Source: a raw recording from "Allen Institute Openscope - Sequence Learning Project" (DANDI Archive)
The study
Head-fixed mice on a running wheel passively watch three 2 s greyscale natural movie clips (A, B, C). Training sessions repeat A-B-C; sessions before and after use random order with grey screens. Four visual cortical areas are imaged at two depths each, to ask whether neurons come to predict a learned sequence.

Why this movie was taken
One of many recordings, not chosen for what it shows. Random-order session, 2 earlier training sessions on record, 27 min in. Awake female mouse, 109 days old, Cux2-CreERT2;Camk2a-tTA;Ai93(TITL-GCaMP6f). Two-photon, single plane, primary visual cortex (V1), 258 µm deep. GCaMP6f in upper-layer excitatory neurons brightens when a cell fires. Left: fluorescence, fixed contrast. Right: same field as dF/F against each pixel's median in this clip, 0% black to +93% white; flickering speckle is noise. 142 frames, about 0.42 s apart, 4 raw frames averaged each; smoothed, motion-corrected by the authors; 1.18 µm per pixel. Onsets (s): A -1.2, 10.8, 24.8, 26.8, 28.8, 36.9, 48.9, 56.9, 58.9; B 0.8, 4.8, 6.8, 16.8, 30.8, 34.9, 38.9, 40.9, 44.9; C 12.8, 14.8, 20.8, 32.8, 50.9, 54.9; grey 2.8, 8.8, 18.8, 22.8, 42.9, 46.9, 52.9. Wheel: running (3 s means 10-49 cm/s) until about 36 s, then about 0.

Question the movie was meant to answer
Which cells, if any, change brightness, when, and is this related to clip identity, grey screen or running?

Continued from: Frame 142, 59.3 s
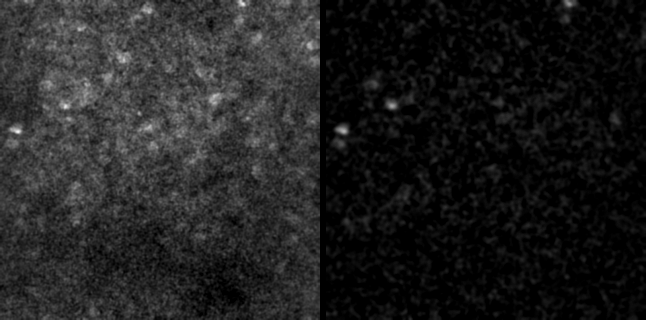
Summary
V1's upper-layer excitatory neurons combine visual input relayed through layer 4 with local recurrent, inhibitory and top-down signals. Spikes admit calcium, which brightens GCaMP6f and takes up to a second or more to clear after a burst. The population stayed sparse throughout: a few somata fired strongly while most sat near their medians, and the active set changed within seconds. During running, one isolated soma stayed active from 0 s across clips and grey to about 15 s, while others fired briefly. C recruited a strong succession at 14.7-16.8 s, partly repeated in the same order at 21.4-22.7 s. Near silence at 26.1 s gave way to paired bursts at 27.3 s, then a mid-A wave at 30.3 s and a B response at 31.5-32.4 s that resembled the first B. The mouse stopped near 36 s. A lull at 37.8-39.9 s was followed by strong bursts from 41 s, silence in grey at 47.5 s, and large bursts in another grey at 54.2-54.6 s. A new small group was firing around the repeat of A at 59.3 s.

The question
Yes for clip identity at the population level, only tentatively for single cells. The diffuse neuropil signal followed the clips: in most of the nine Bs it rose to about 10% above its median near 1 s and fell by the end; it dipped through A after a brief high start and stayed low early in grey. Clip and phase explained about 44% of its variance, and B gave the same rise in two other sessions of this mouse with other orders. Neuropil is known to respond more reliably than nearby somata [PMC5519560]. Stray monitor light cannot be fully excluded, but the signal was stronger in brighter tissue, as indicator fluorescence would be. Soma patterns, measured against local background, were also more alike between repeats of one clip than between different clips, during running and, less securely, at rest; shifting the stimulus times removed the effect during running. The best single-cell candidates are a top-border cell firing 1.3-1.6 s into B in four of five Bs during running, and an upper cell firing 1.5-1.8 s into C in four of six Cs. Many responses failed on some repeats, which fits the gain-variable, brief episodes reported for V1 natural-movie responses [PMC8397750]. Grey did not fix somatic activity: V1 was quiet at 47.5 s but bursting at 43.7 and 54.6 s. Running was not required for strong firing, but as it slowed the responding cells changed: same-clip patterns no longer matched across the stop, and fewer cells were active per frame (about 2 versus 3.5). Other work finds that locomotion can alter stimulus preference as well as gain [PMC13082715]; one stop cannot separate this from slow drift or arousal.

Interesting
First, B and C each had one set of followers during running and, for B at least, another at rest. The top-border and lower neurons fell silent in B, while an inner and an upper central neuron took up B from 35.7 s. State-dependent routing of visual input might explain it. Confidence in the change is moderate, in running as its cause low; many starts and stops within one session would test it.

Second, neuropil followed B even at 39.5 s, when no soma fired strongly. Incoming axons may carry the clip reliably while local neurons sample it sparsely. The contrast is clear, its source uncertain; imaging labelled thalamic or feedback axons, with the monitor light blocked as a control, would test it.

Third, stationary grey produced either silence or large delayed bursts, and one inner neuron fired in two of the three greys. Arousal or recurrent input might explain this. The contrast is clear, the cause a guess; pupil and face video over many grey periods would test it.

